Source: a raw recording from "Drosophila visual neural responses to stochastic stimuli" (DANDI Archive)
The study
The authors image neurons of the motion-detection circuit in the optic lobe of living fruit flies during visual stimulation, and alter ion channel expression in single cell types to ask how input timing sets the speed tuning of motion detection. Direction-selective T4 cells (light edges) receive excitation from Mi1 and Tm3 and inhibition from Mi4 and the amacrine cell CT1.

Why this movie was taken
It is one of many recordings of Mi1 activity, here from a female control fly with no manipulation listed (Mi1_GC6f); other flies in the set carry RNAi against the potassium channel slowpoke in Mi1. One panel shows two-photon fluorescence (930 nm excitation) of GCaMP6f in Mi1, brighter when calcium rises. The clip is a late excerpt (raw frames 9413-10192 of 11576), 195 frames over 0-59.69 s, each averaging 4 raw frames (about 0.31 s), so faster changes are blurred. Times assume 13 Hz; the series header says 3 Hz, taken to be an error. Scale and stimulus times are not stored. Light smoothing, fixed contrast. Frames appear already motion-corrected, so jumps and black margins can occur; stripes or uniform flicker are probably stray stimulus light. No structures are labelled, and the clip was not chosen for its content.

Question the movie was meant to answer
How does calcium in unmanipulated Mi1 neurons vary over time during a visual stimulation session?

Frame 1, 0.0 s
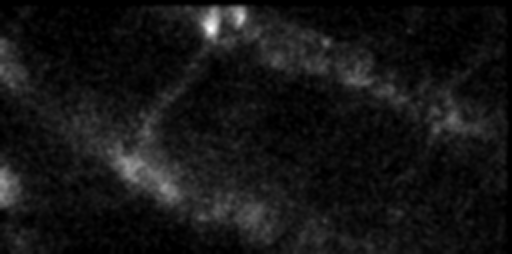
Mi1 neurons are columnar cells of the medulla, roughly one per point in visual space. From other work, each sends a neurite from a cell body in the medulla cortex through the neuropil, with arbors mainly in layers M1, M5 and M9-10. L1, which releases glutamate and is hyperpolarised by light, normally inhibits Mi1. Brightening lifts that inhibition, so Mi1 depolarises, calcium enters, and its cholinergic terminals in M10 excite T4. The wider study asks how channels such as slowpoke, a calcium-activated potassium channel, set the timing of this signal. Here slowpoke is not targeted, so GCaMP6f should report the normal range of Mi1 calcium activity.

The labelled arbors form two separate bands, joined by a thin process that is probably an Mi1 neurite crossing between layers, although which layers they are cannot be told from this frame. Most of the arbor signal is low, consistent with many columns near resting calcium. Two neighbouring profiles where the neurite meets one band are far brighter, and the opposite band is moderately bright near the neurite's other end. These could be active columns, but stronger expression or denser membrane in the focal plane would look the same; only changes over time can separate them.

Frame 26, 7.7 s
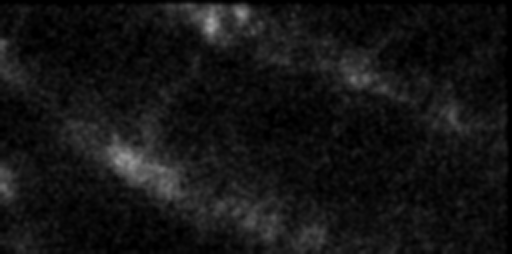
Individual Mi1 columns raise and lower calcium on their own schedules, as expected if each cell follows light at its own point in visual space. Many arbors in both bands brighten by 1.2 s. The paired profiles then fade to near the level of their surroundings by 5.2 s, while a column further along the same band stays bright. By 6.5 s the pair has recovered and a more distant column has also brightened again. Because neighbours diverge, uniform stray light or focus drift cannot explain it all. It also settles the earlier doubt: the pair's brightness is largely calcium, though denser expression may add to it.

Calcium rises along whole cells: neurites leaving the active columns toward the opposite band show at 6.5 s and are nearly lost by 7.7 s, when most arbors are dim. Probably local brightening relieves L1 inhibition and depolarisation spreads along the neurite, with darkening or calcium clearance ending each episode. Stimulus times are unknown, so this link is a guess.

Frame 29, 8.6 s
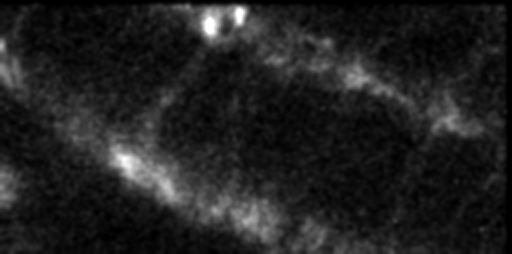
Mi1 neurons across many columns now raise calcium together, in contrast to the column-by-column divergence seen earlier. By 8.0 s the pair has gained about a quarter, but opposite-band arbors rise at least as early: those where the pair's neurite lands gain a quarter to a half, and a cluster just beyond them roughly doubles. All keep climbing to 8.6 s. The more distant columns in the pair's band gain mostly in the last step. The neurite from the pair is visible again by 8.0 s, and a second, fainter one leads from the most distant column toward the opposite band by 8.6 s, so calcium probably rises along whole cells. No band clearly leads at this time resolution.

The shared rise would fit brightening over a wide part of visual space, which would relieve L1 inhibition of many Mi1 cells at once. Climbing for nearly a second is slow for GCaMP6f, suggesting sustained or repeated drive. The space between the bands stays dark, arguing against stray light, but the arbors also look sharper, so refocusing may contribute.

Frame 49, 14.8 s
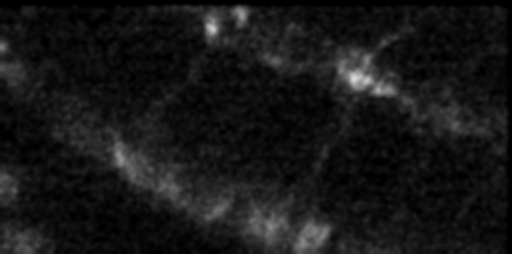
Mi1 calcium stays raised over much of the field for about two seconds, then activity shifts from one set of columns to another. The pair and the arbors where its neurite lands remain close to their 8.6 s level until 10.5 s, apart from brief shared dips near 9.5 and 10.2 s. Most arbors dim by 10.8 s, though the pair also changes shape then, so tissue movement may deepen the dip. By 11.7 s the pair and the opposite band near its neurite are bright again, but the most distant column in the pair's band stays dim. The pair then fades by 12.6 s, while a column between it and that distant one climbs to a peak near 14.5 s and is still bright at 14.8 s.

This newly active column reveals a neurite toward the opposite band, where two arbor clusters near its projected end have also brightened by 13.8 s. This supports calcium rising throughout single Mi1 cells. Another process leaves the column on the far side; if it belongs to the same cell, this band is probably not the terminal M9-10 layer. Brightening at different visual points would explain the handover, though without stimulus times that is a guess.

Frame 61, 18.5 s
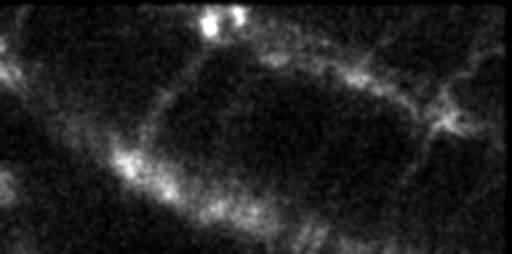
Mi1 activity passes to the other columns again, then many cells rise together. The column that was bright at 14.8 s stays active until about 16.0 s, then fades. By 17.2 s the two opposite-band clusters near the end of its neurite have faded too, strengthening the case that they belong to the same cell. Meanwhile the most distant column brightens from 15.4 s and its neurite stands out at 16.6 s. The pair, its neurite and the opposite-band arbors where that neurite lands jump at 16.6 s and, after fluctuating, are brightest at 18.5 s, when intermediate arbors in both bands also gain.

Local brightening at successive visual points, then over a wider area, could produce this, but stimulus times are missing.

The distant column now also shows a process on its far side, as the earlier column did. Round profiles like cell bodies lie outside the opposite band, both here and in another recording of this fly. Mi1 has dendrites in M1 and M5, axon endings in M9 and M10, and a cell body in the cortex around the neuropil (PMC5991427). The opposite band is therefore probably M1, the pair's band M5, and the far-side processes axons heading for M9-10.

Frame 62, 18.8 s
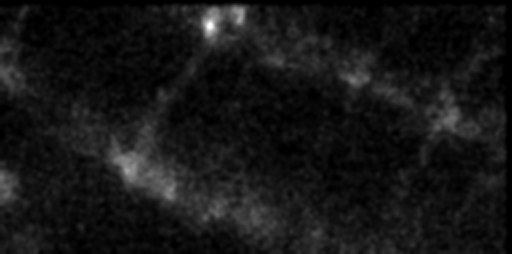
Mi1 signal falls across all visible columns at once, within a single 0.3 s step. The pair, the arbors where its neurite lands and the distant column each lose about two fifths, and the opposite-band clusters matched to the intermediate column lose about half. The pair remains brightest, and its neurite stays faintly traceable. The round profile outside the opposite band loses only about a sixth, so light collection has not simply dropped everywhere alike.

If this is calcium, a widespread darkening would explain it: L1 would depolarise and release glutamate again, inhibiting many Mi1 cells together while pumps and buffers clear their calcium. A fall this large and uniform is near the fast limit of GCaMP6f decay. The pair, its neurite and the distant arbor keep their outlines and positions, so loss of focus is not evident, although a small axial shift cannot be excluded. Because every column falls together, the step says less about local visual drive than the earlier column-by-column handovers.

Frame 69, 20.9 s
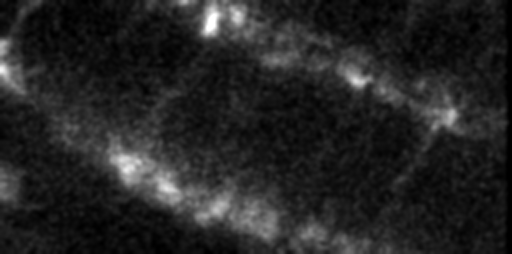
Mi1 calcium probably falls further and then rises again across many columns, although tissue movement accounts for part of the change. After a brief partial recovery at 19.1 s, both bands sink to a low at 19.4-19.7 s, so the drop at 18.8 s began a longer dim phase. From 20.0 s, arbors in both bands climb for about a second. By 20.9 s the opposite band resolves into a row of bright clusters, probably one or a few columns each, and the distant column's neurite is clear again.

A widespread brightening that lifts L1 inhibition would fit this gradual, shared rise, but stimulus times are missing. Focus has also changed: the pair recovers while its neurite stays fainter than at 19.1 s, breaking their earlier coupling, and more arbor appears beside the pair. The neurite has therefore probably left the plane, and the sharper clusters cannot be read as calcium alone.

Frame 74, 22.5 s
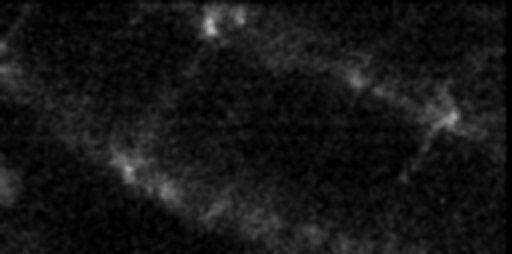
Mi1 calcium stays raised across many columns until about 21.8 s, then falls in both bands over the next 0.6 s. The opposite band loses most: its two brightest clusters fade stepwise from 21.8 to 22.5 s and the arbors beside them sink close to background. The pair dims too, as does the intermediate column. The distant column is the exception, keeping much of its brightness while its neurite stays distinct.

This decline takes two steps, which suits GCaMP6f as calcium is cleared better than the abrupt drop at 18.8 s. A wide darkening, with L1 inhibition returning, could cause it, while the distant column's visual point stays bright or darkens later; without stimulus times this is a guess. Both columns' neurites remain traceable as the arbors fade, so the cells have not simply left focus. However, the distant neurite is visible over a shorter length at 22.5 s, so a slight tilt or shift probably contributes to the last step.

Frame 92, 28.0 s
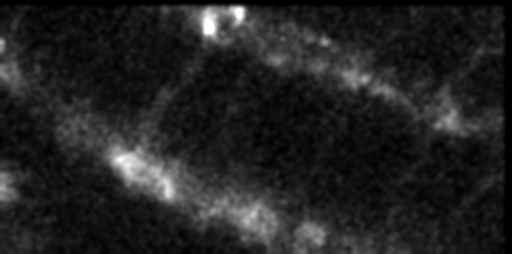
Mi1 cells go through two rounds of shared calcium rise, separated by roughly two seconds of low activity. Both bands recover by 23.4 s, when the opposite band again resolves into a row of clusters, then decline through 24.3 s to a low near 25 s. Many arbors then recover slightly before jumping together at 26.8 s. They drop for a single frame at 27.1 s, recover at 27.4 s and climb to a higher level by 28.0 s.

The second rise is uneven. The pair, its neurite and the arbors where that neurite lands gain most, while the distant column gains modestly. The pair keeps its outline throughout, so focus alone cannot explain the rise, and its renewed coupling with the neurite again suggests a single cell or neighbouring ones. Strong brightening at their visual points, weaker elsewhere, could explain it, with the 27.1 s dip a brief darkening or an imaging fluctuation; stimulus times are missing.

Movement deepens the 25.2 s low, when the pair loses its shape. The distant column's neurite is hard to trace by 28.0 s even as its arbor brightens and its far-side process shows, so the plane has probably shifted there.

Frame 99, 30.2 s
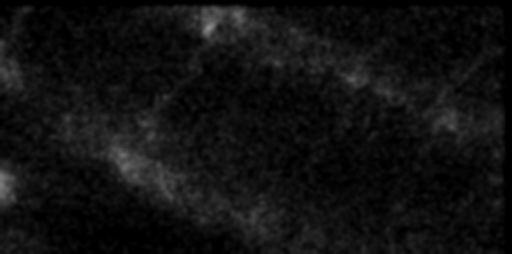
Mi1 cells hold their shared calcium rise for about half a second, then lose it over more than a second. The pair stays near its peak to 28.6 s, and its neurite is traceable along almost its whole length from 28.3 to 28.9 s. A dip at 28.9 s partly recovers at 29.2 s; then the pair, its neurite and the opposite-band arbors where it lands fade together through 29.8 s, further support for one cell or close neighbours. The distant column loses less, and still stands out at 29.8 s.

A decline this gradual, with outlines kept, is probably mostly calcium. It is slower than GCaMP6f alone would impose, so excitation may taper off while L1 inhibition returns, but stimulus times are missing.

The further fall at 30.2 s is less secure: the pair loses its shape and its neurite becomes thin and broken, so movement probably contributes. The round profile outside the opposite band loses only about a quarter of its signal from 28.0 to 30.2 s while the pair loses about three fifths. It is probably a cell body in the medulla cortex, where calcium may change more slowly than in the arbors.

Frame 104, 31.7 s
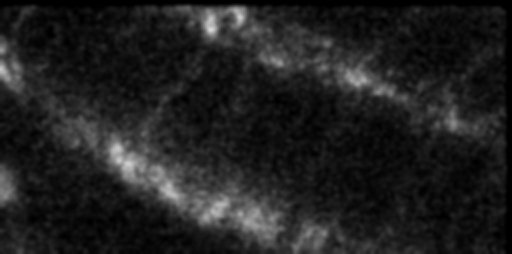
Mi1 cells stay at low calcium for about 1.2 s, then brighten across both bands within one 0.3 s step. A small recovery at 30.5-30.8 s, mainly in the opposite band, does not last. By 31.7 s the opposite band again resolves into a row of clusters, including arbors far from where the pair's neurite lands. The pair, its neurite, the intermediate column and the distant column also gain. This rise is more evenly shared than the one at 28.0 s, which favoured the pair.

Widespread brightening that relieves L1 inhibition could drive this, and GCaMP6f can rise that fast, but stimulus times are missing. The round profile outside the opposite band joins in weakly, gaining about a third while the pair and landing arbors gain two thirds or more, as a cell body with smaller calcium changes might. The pair, which had lost its shape at 30.5-31.1 s, separates cleanly again, so refocusing probably enlarges the jump.

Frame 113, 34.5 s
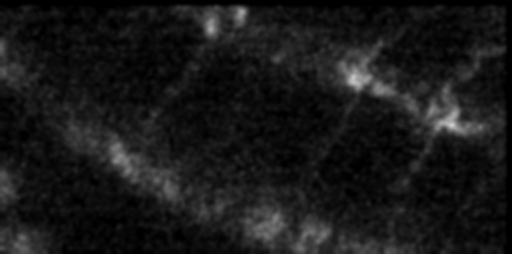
Mi1 activity narrows from a shared rise to a few columns, which then peak in turn. A column between the pair and the intermediate one is active first: its neurite shows at 32.0-32.6 s, the opposite-band cluster near its projected end is brightest at 32.3 s, and all three fade by 33.2 s. The intermediate column climbs by 32.6 s and stays high to about 34.2 s, while the two clusters near the end of its neurite outlast most of their band. By 34.5 s it and those clusters have dimmed, whereas the distant column has risen to match it.

This third matched arbor, neurite and cluster strengthens the view that calcium rises throughout single Mi1 cells. Local brightening moving across visual space could drive the handover, but stimulus times are missing. Sharper focus probably helps reveal the thin processes, yet cannot readily explain these opposite changes.

The intermediate and distant columns now show far-side processes together. Leaving the side away from the cell bodies, they fit axons continuing from M5 toward M9-10.

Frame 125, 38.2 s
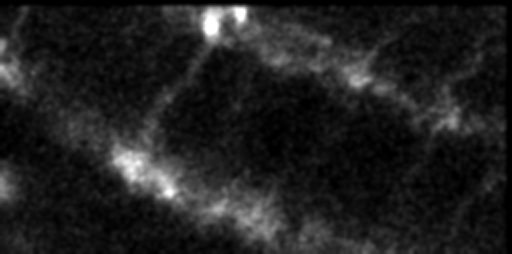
Mi1 activity moves from the distant and intermediate columns back to the pair, in two steps. The intermediate and distant columns are brightest at 35.4 s, with the distant neurite distinct. The clusters matched to the intermediate column brighten at the same moment, then fade with it by 36.3 s, further support for their link. The pair and its landing arbors have already partly recovered at 35.4 s, and hold that level through the other columns' low near 36.9 s. The pair, its neurite and the landing arbors then surge by 37.5 s and are higher still at 38.2 s, while the distant column and its neurite change much less.

Because outlines hold from 36.9 to 37.5 s, the surge is probably mostly calcium, as at 28.0 s. Its return in the same columns suggests repeated strong brightening at their visual points, or simply stronger GCaMP6f expression there; stimulus times are missing. The pair's dimness at 35.1 s is less secure, since the tissue shifts and its neurite nearly vanishes.

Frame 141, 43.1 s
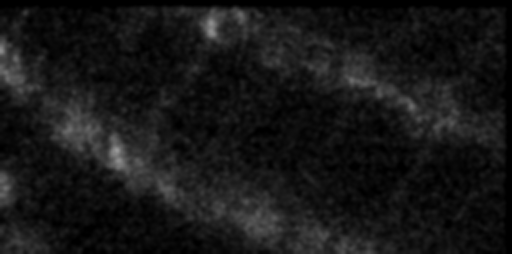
The Mi1 cells of the pair hold calcium high for about five seconds, their longest sustained episode so far, while their neighbours fluctuate around them. Both bands fade somewhat to 39.7 s, but the pair stays bright and its neurite remains traceable. Many columns rise again to a peak at 40.3 s: the landing arbors split into two bright clusters, and the distant column regains its arbor and neurite. This rise ebbs by 40.9 s, and a second, smaller one follows at 41.8 s, when the pair's neurite is at its brightest and opposite-band arbors beyond the landing site gain too. The pair and its neurite are still clear at 42.2 s.

Persistent light at the pair's visual points, with wider brightening added at 40.3 and 41.8 s, could explain this, but stimulus times are missing, and high GCaMP6f expression may exaggerate the pair's persistence.

By 43.1 s the pair, neurite and landing arbors have dropped sharply, yet the opposite-band arbors just beyond the landing site, away from the distant column, keep most of their signal. Calcium may be passing to other Mi1 cells, but the pair now looks ring-like and its neurite is nearly lost, so a focal shift probably contributes to both changes.

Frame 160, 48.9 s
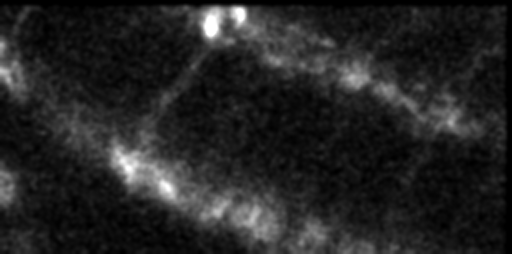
Mi1 activity passes from the intermediate column to the pair, then broadens to many columns. The intermediate column climbs by 44.0 s and peaks near 44.9 s, when a short stretch of its neurite shows and its matched opposite-band clusters are also bright, again linking them. Both bands dip at 45.5-45.8 s, though this column keeps part of its signal. The pair, its neurite and the landing arbors recover by 47.1 s and, apart from a single-frame dip of the whole field at 47.7 s, stay high at 48.0 s. From 44.9 to 48.0 s the pair gains about a quarter while the intermediate column loses half, an opposite change that focus alone cannot readily explain.

By 48.9 s, calcium rises across both bands: the landing arbors again form two bright clusters, and the distant column regains its arbor, neurite and far-side process. Local brightening followed by wider brightening would fit, but stimulus times are missing. The pair's outline is the same at 48.0 and 48.9 s, so refocusing probably adds little to this final rise.

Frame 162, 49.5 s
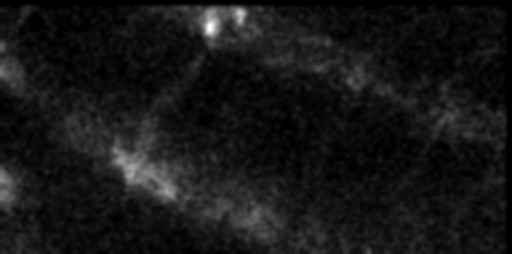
Mi1 cells lose their shared calcium rise within about 0.6 s, in two steps. Both bands drop most by 49.2 s, when the two landing clusters lose their bright cores, and they fade again by 49.5 s. The loss is uneven: opposite-band arbors further along toward the distant column sink close to background, while the pair, its neurite and the landing arbors dim but remain the clearest signals in the circuit, as in several earlier episodes.

This pace is compatible with GCaMP6f decay once excitation stops. Wide darkening that restores L1 inhibition could cause it, with calcium lingering in the most strongly driven or most heavily labelled cells; stimulus times are missing. The round profile outside the opposite band loses only about a tenth, which argues against a uniform loss of light. The pair and landing arbors keep their outlines, so focus probably contributes little there. It may matter more at the distant column, whose far-side process sharpens at 49.2 s and then fades.

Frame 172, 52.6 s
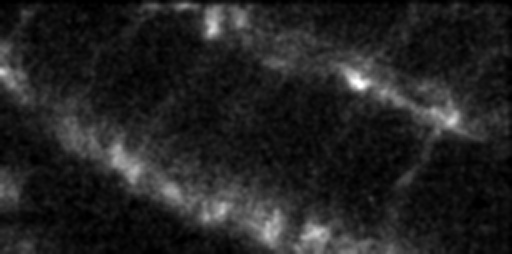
Mi1 activity stays centred on the pair for about two seconds, falls briefly, then rises widely and shifts toward the intermediate and distant columns. The pair, its neurite and the landing arbors recover at 49.8 s and again at 50.8 s, when other opposite-band arbors also gain and the round profile outside that band reaches its brightest since early in the excerpt. All of these sink at 51.4-51.7 s. Both bands then jump by 52.0 s, when the pair and landing arbors are among the brightest. By 52.6 s these have eased and the pair's neurite is nearly lost, while the intermediate and distant columns climb further and opposite-band clusters on their side brighten.

Wide brightening followed by local brightening at those columns' visual points would fit, with L1 inhibition lifting longest there, but stimulus times are missing. Focus probably contributes: at 51.7 s the pair loses its shape, and by 52.6 s a sharp strand joins the two columns and the distant neurite takes a more curved path than at 49.5 s. The round profile barely changes through the rise itself, arguing against stray light.

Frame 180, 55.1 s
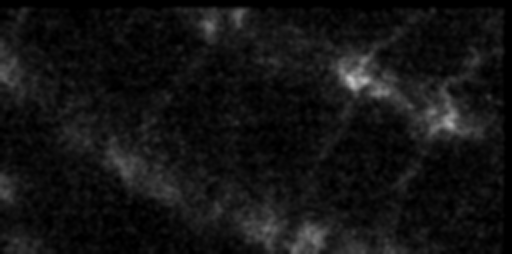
Mi1 activity narrows to the intermediate column, which stays high for about two seconds as the wider rise ends. This column brightens by 52.9 s and keeps its bright core to 54.8 s, with its neurite and far-side process visible. Its two matched opposite-band clusters stand out to 54.2 s, while the landing arbors and the rest of that band have mostly faded by 53.5 s and the pair has dimmed. The distant column and its neurite are strongest at 52.9 s, then settle lower.

Sustained light at the intermediate column's visual point, with L1 inhibition returning elsewhere, would fit, but stimulus times are missing. The clusters weaken by 54.8 s, before their column does; arbors of one cell may differ in calcium clearance, but a tilt in focus could also do this.

By 55.1 s the intermediate column and its clusters drop, and the pair dims too. Both columns' processes remain traceable, so falling calcium probably contributes more than lost focus.

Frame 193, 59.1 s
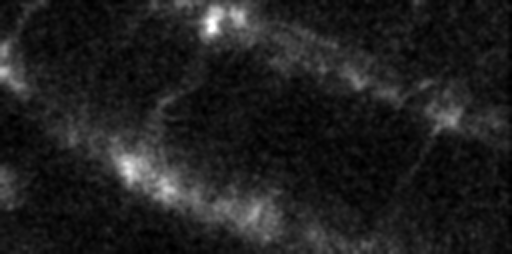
Mi1 activity passes from the intermediate column back to the pair, a gradual handover over about two to three seconds. The landing arbors begin to gain by 55.7 s and split into two bright clusters by 57.2 s. The pair climbs to a first peak near 57.8 s, when its neurite is traceable almost to them; both dip briefly at 58.2 s and then rise further. Meanwhile the intermediate column fades to 58.2 s and its matched clusters have sunk by 57.8 s, the same pairing of arbors across bands as before. Opposite changes with outlines kept point to calcium. Brightening at the pair's visual points as L1 inhibition returns elsewhere would fit, but stimulus times are missing.

By 59.1 s opposite-band arbors gain more widely, including those beyond the landing site. This step is less secure: the pair shifts and its neurite looks kinked, so tissue movement probably contributes. Only the nearer of the intermediate column's two clusters recovers clearly, so the two may not belong to a single cell: the farther one has followed that column closely throughout, the nearer one only in part.

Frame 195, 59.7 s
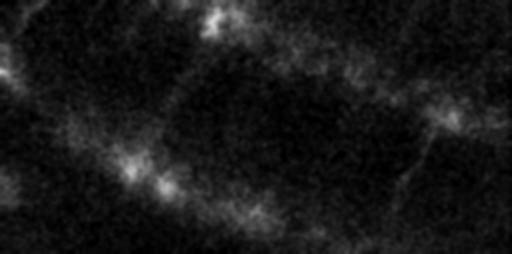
Mi1 cells begin to lose the wider calcium rise as the excerpt ends. Both bands hold most of their signal to 59.4 s, when arbors around the intermediate column are still clear, then fall within one step by 59.7 s. The two landing clusters lose their bright cores but, with the pair, remain the clearest signals, while arbors between the pair and the distant column fade towards background. The distant column changes less. Returning L1 inhibition after a wide darkening could cause this, but stimulus times are missing.

Focus also shifts: the pair's neurite loses its kink and becomes a faint, smoother line, supporting tissue movement at 59.1 s, while the distant neurite now bends. The separate profile beyond the opposite band stays visible, arguing against a uniform loss of light.

Over the minute, these unmanipulated Mi1 cells alternated between shared rises and column-by-column activity; the handovers with outlines kept are the most secure evidence for local calcium changes.

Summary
Mi1 neurons carry light-increment signals through medulla columns to T4. From other work, brightening hyperpolarises L1, relieves its glutamatergic inhibition of Mi1, and lets calcium rise. Here, GCaMP6f reported activity in two arbor bands joined by thin neurites. Round profiles like cell bodies lie outside one band, and processes leave the other on its far side. As Mi1 has dendrites in M1 and M5 and axon endings in M9-10 (PMC5991427), the opposite band is probably M1, the pair's band M5, and the far-side processes axons.

Mi1 activity alternated between two modes. In shared rises, many columns in both bands brightened together (about 8.6-10.5, 18.5, 20.9, 28.0, 31.7, 40.3, 48.9 and 52.0 s), then dimmed over roughly 0.3 s to more than a second. Between them, single columns took turns: an intermediate column near 14.5 s, successive columns from 32.0 to 34.5 s, the intermediate column again at 52.9-54.8 s, then the pair by 57.8 s. The pair's activity recurred about every 10 s, while the intermediate column's largest episodes came about 20 s apart. Two other control flies also showed a component near 10 s, so the rhythm probably follows the stimulus. Wide and local brightening could produce the two modes, but this is a guess without stimulus times. Tissue movement exaggerated several changes, notably near 25.2, 31.7 and 59.4 s.

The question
The movie answers this partly. Unmanipulated Mi1 calcium fluctuates throughout the minute, with rises lasting from about half a second to several seconds, both shared and column-specific. The best evidence for local activity is opposite change with outlines kept: 32.0-34.5 s, 44.9-48.0 s and 55.1-57.8 s. The surge at 36.9-37.5 s is probably mostly calcium, and the rise from 26.8 to 28.0 s kept its outlines too, despite a whole-field dip at 27.1 s. Such single-frame dips (also at 47.7 s) involve every column; they could be fast shared responses or imaging fluctuation. Shared changes are less secure where the pair changes shape (20.6-22.2, 24.9-25.5, 30.5-31.1 and 59.4 s). Response latency, speed tuning and the effect of slowpoke cannot be judged without stimulus times, finer time resolution and a matched comparison with knockdown flies.

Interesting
1. Neurites brighten with arbors in both bands. Once fluctuation shared by the whole field is removed, each of four columns still varies together with its own neurite and its own opposite-band cluster. Calcium may enter along the whole Mi1 cell, or depolarisation may spread and open channels locally. I am fairly sure of the coupling, but not that each match is one cell. Sparse labelling with fast line scans along one neurite would test this and show which end leads.

2. The pair is repeatedly the brightest site and stays high for about five seconds before 43.1 s. Its columns may receive stronger or longer drive, or simply carry more GCaMP6f. Its recurrence near 10 s, out of step with the intermediate column, points to different visual drive, but confidence is low. Mapping receptive fields and normalising to a calcium-independent red marker would separate these.

3. The round profile outside the opposite band follows the pair loosely and more slowly, joins the 31.7 s rise weakly and barely responds at 52.0 s. It is probably a cell body in the medulla cortex, with calcium that clears more slowly than in arbors, though focus drift could also hide it. Confidence is moderate for its identity and low for its calcium; a z-stack and volumetric imaging would decide.

